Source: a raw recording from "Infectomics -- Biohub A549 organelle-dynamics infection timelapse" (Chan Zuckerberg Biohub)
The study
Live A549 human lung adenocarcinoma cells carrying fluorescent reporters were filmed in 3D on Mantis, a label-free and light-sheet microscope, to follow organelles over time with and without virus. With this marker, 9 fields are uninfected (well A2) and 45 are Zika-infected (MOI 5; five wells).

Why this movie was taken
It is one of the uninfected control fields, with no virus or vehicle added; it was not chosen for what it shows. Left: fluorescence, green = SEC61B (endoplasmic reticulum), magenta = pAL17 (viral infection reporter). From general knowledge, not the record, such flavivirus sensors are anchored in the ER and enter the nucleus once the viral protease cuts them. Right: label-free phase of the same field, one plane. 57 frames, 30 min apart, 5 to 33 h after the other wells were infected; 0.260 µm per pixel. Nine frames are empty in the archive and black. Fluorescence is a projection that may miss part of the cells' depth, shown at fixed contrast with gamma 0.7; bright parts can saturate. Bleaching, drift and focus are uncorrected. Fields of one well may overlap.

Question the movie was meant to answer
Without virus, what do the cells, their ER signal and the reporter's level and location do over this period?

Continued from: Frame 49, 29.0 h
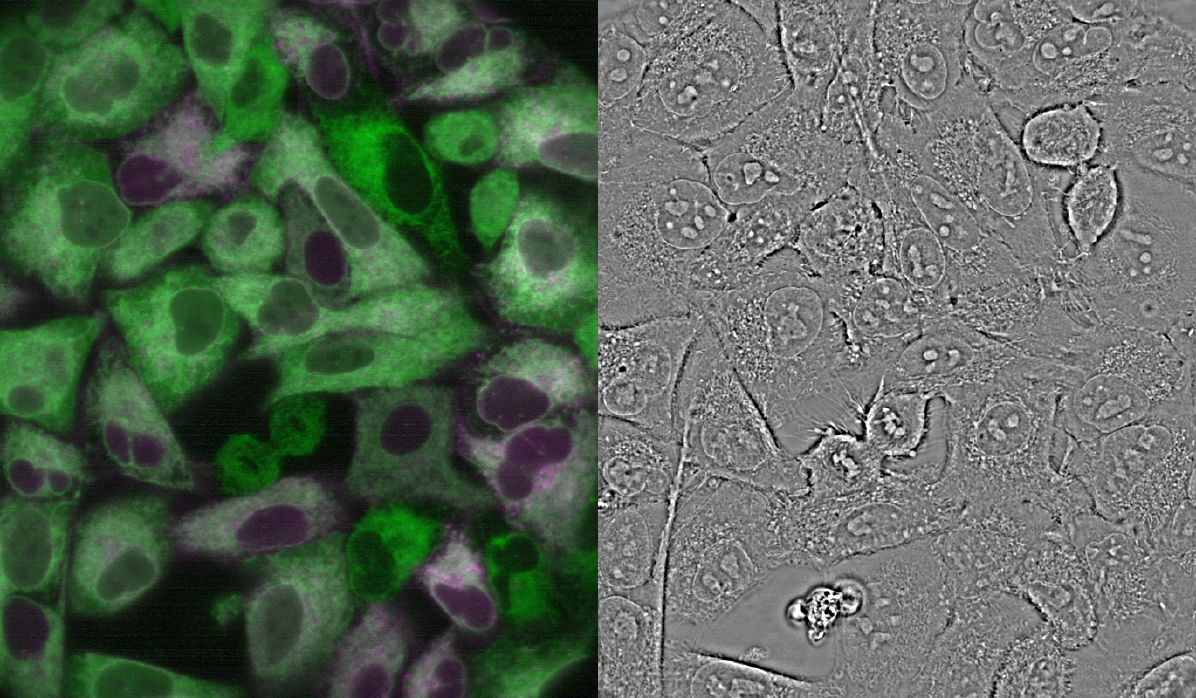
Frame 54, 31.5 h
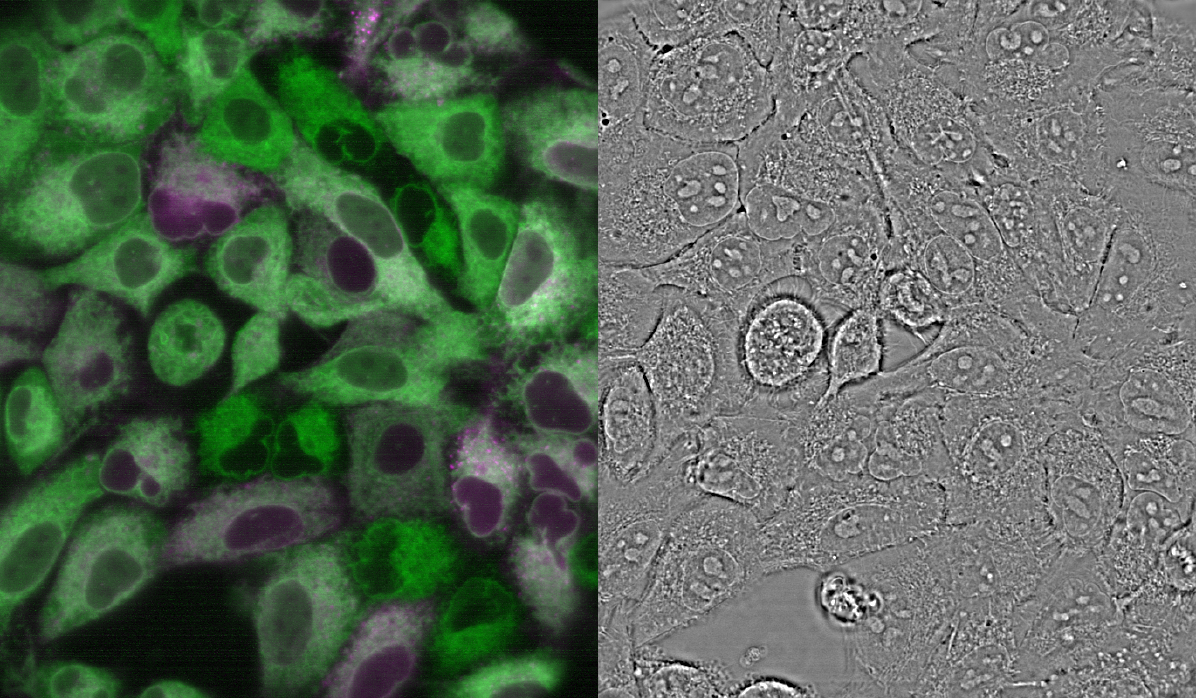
Division continues across this uninfected sheet, and the two telophases suspected at 29.0 h are confirmed. The low-sensor pair beside the central gap has SEC61B-lined nuclear compartments by 29.5 h, and they remain lobed two hours later. The upper-right sisters also rebuild nuclei by 29.5 h.

At the right margin, a strong expresser loses its nuclear outline around a dark chromosome zone at 29.5 h. By 30.5 h it is replaced by cells with re-formed nuclei, which later look multilobed. The elongated low-sensor cell in the upper island draws in, its nuclear outline breaking up around a plate visible in phase at 30.5 h. Two daughters follow at 31.0 h and regain SEC61B-lined nuclei by 31.5 h. Repeated envelope breakdown and reassembly therefore returns the sensor each time to the same mainly cytoplasmic pattern without virus.

Round cells at the left and lower margins also appear to divide. In the centre, one cell rounds within half an hour, SEC61B surrounding and piercing irregular dark patches, probably prometaphase. Its neighbour becomes two compact bodies, likely daughters, though their nuclei are unresolved.

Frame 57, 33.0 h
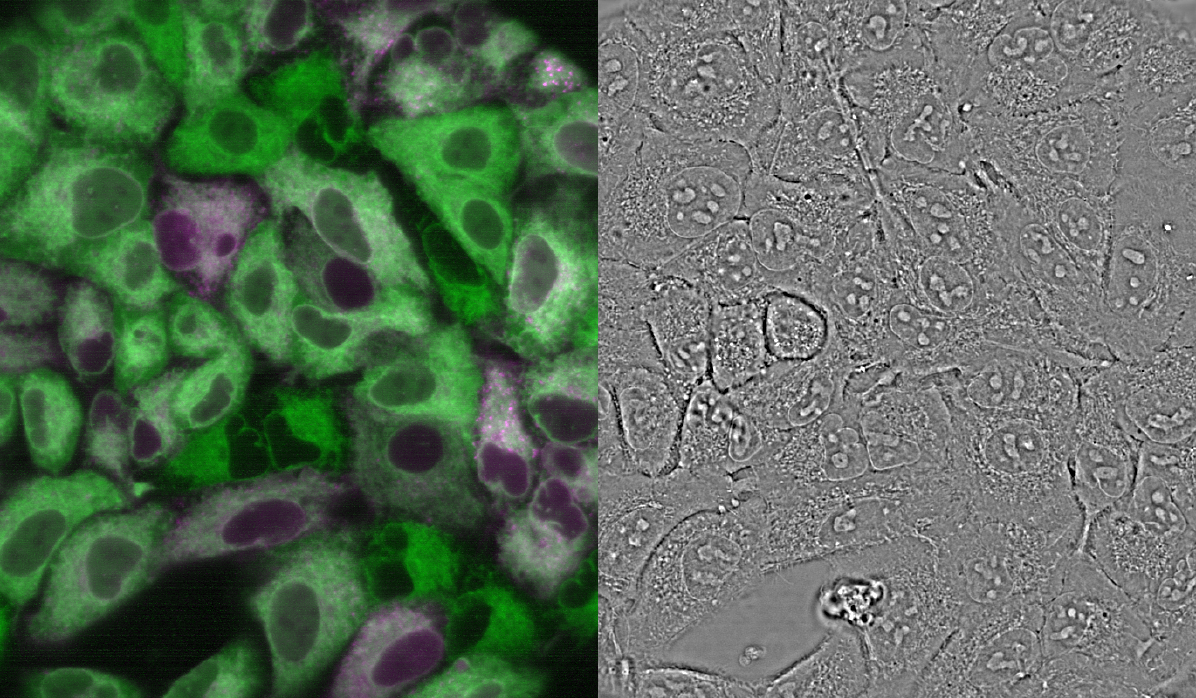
Two neighbouring mitoses finish, and a third pair is confirmed, so the uninfected sheet is still proliferating at the end of the movie. The central prometaphase cell is still round at 32.0 h, SEC61B ringing a dark chromosome zone, then becomes two small daughters by 32.5 h, with small nuclear areas re-forming in each by 33.0 h. Beside it, a sensor-positive cell rounds at 32.0 h around a bar-like plate. It has divided by 32.5 h, and both daughters show re-formed nuclei by 33.0 h. The two compact bodies noted earlier are indeed daughters: they spread and gain SEC61B-lined, indented nuclei.

The lobed nucleus of a strong expresser, a daughter of the cleft-nucleus cell, resolves into a large and a small territory, with no sign of mitosis. In a nearby cell, large and small territories seen at 32.0 h look like one nucleus by 33.0 h, so such pieces can be lobes and not micronuclei. The low-sensor sisters by the central gap keep lobed nuclei.

To the end, then, sensor stays weaker in nuclei than in the cytoplasm around them, near 0.4 in the strong expressers at 33.0 h. Some hold more than their SEC61B share, a faint virus-free background. It does not simply follow expression, because several cells with moderate cytoplasmic sensor show no excess.

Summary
These uninfected A549 cells crawl, divide and fill open substrate, going from loose islands at 5.0 h to a nearly continuous sheet with one remaining lower gap at 33.0 h. Divisions recur: the bridging cell (7.5-8.5 h), the compact migrating cell (12.5 h), the left-margin cell (17.0-19.0 h), five divisions between 26.5 and 29.0 h, and central pairs at 32.5 h. As cells enter mitosis, SEC61B-marked ER surrounds dark chromosome zones and nuclear outlines vanish. SEC61B later outlines daughter nuclei, as expected when ER membrane rebuilds the envelope. Between divisions, ER stays dense around nuclei and thins outward, following changes in cell shape and polarity. Nuclei indent, fold and lobe, often reversibly.

The sensor varies greatly between cells but is mainly cytoplasmic and traces the nuclear rim throughout. Nuclei hold weaker sensor than the cytoplasm beside them, about a fifth to a half in spread strong expressers and up to about 0.8 in small, just-divided cells. This exceeds the SEC61B share in many cells, so a minor free pool is probable; it falls on a metaphase plate (18.5 h) and returns in the daughters (19.0-19.5 h).

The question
Largely answered for location. Without virus, no nucleus clearly exceeds its cytoplasm in sensor from 5.0 to 33.0 h. In two Zika fields of the same experiment, sensor-marked nuclei reach a median of about 2 to 3 times their cytoplasm by 16.5 h and about 5 times by 33.0 h, against 0.4 to 0.7 here by the same measure. A nucleus-to-cytoplasm ratio therefore separates infected from uninfected cells, as in a published sensor of this type (PMC9640912); a nucleus that merely looks tinted in the overlay does not. Cells remain motile and proliferative; a blebbed, refractile remnant that drifts in at 6.5 h is probably one dead cell. The ER keeps its perinuclear network and nuclear rim, with no lasting collapse or large inclusions.

Level falls. Mean sensor in cell-covered area drops by about 44% and SEC61B by about 39% between 5.0 and 15.0 h; by 33.0 h sensor is down about half, SEC61B about 29%. Other uninfected and Zika fields show a similar early fall, so it is not specific to these cells; bleaching is likely, but spreading, dilution and early saturation are not separated.

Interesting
1. A faint nuclear pool exists without virus and does not simply follow expression. The bridging cell has strong cytoplasmic sensor but no nuclear excess, while dimmer cells have some. Leakage, host cleavage or overlying membrane could contribute. The pattern is measured in a few dozen cells of a projection; its cause is unknown. Compare a cleavage-site mutant, fragment sizes on blots and single optical sections through nuclei.

2. Some nuclei stay multilobed for hours. The upper-margin sisters persist beyond three hours, and the cleft-nucleus cell passes lobed nuclei to both daughters; one shows a separate small territory by 33.0 h. This could mean excess envelope, slow smoothing or missegregation. Lobing is certain and micronuclei only possible. Use a histone marker, lamin staining and parental A549 cells.

3. The left-margin cell, with several nuclear territories, divided about two hours after its suspected prometaphase. Binucleation or polyploidy could prolong the spindle checkpoint. Confidence is low: it is one cell, and several others finished within about an hour. Time many mitoses against DNA content and inhibit MPS1.

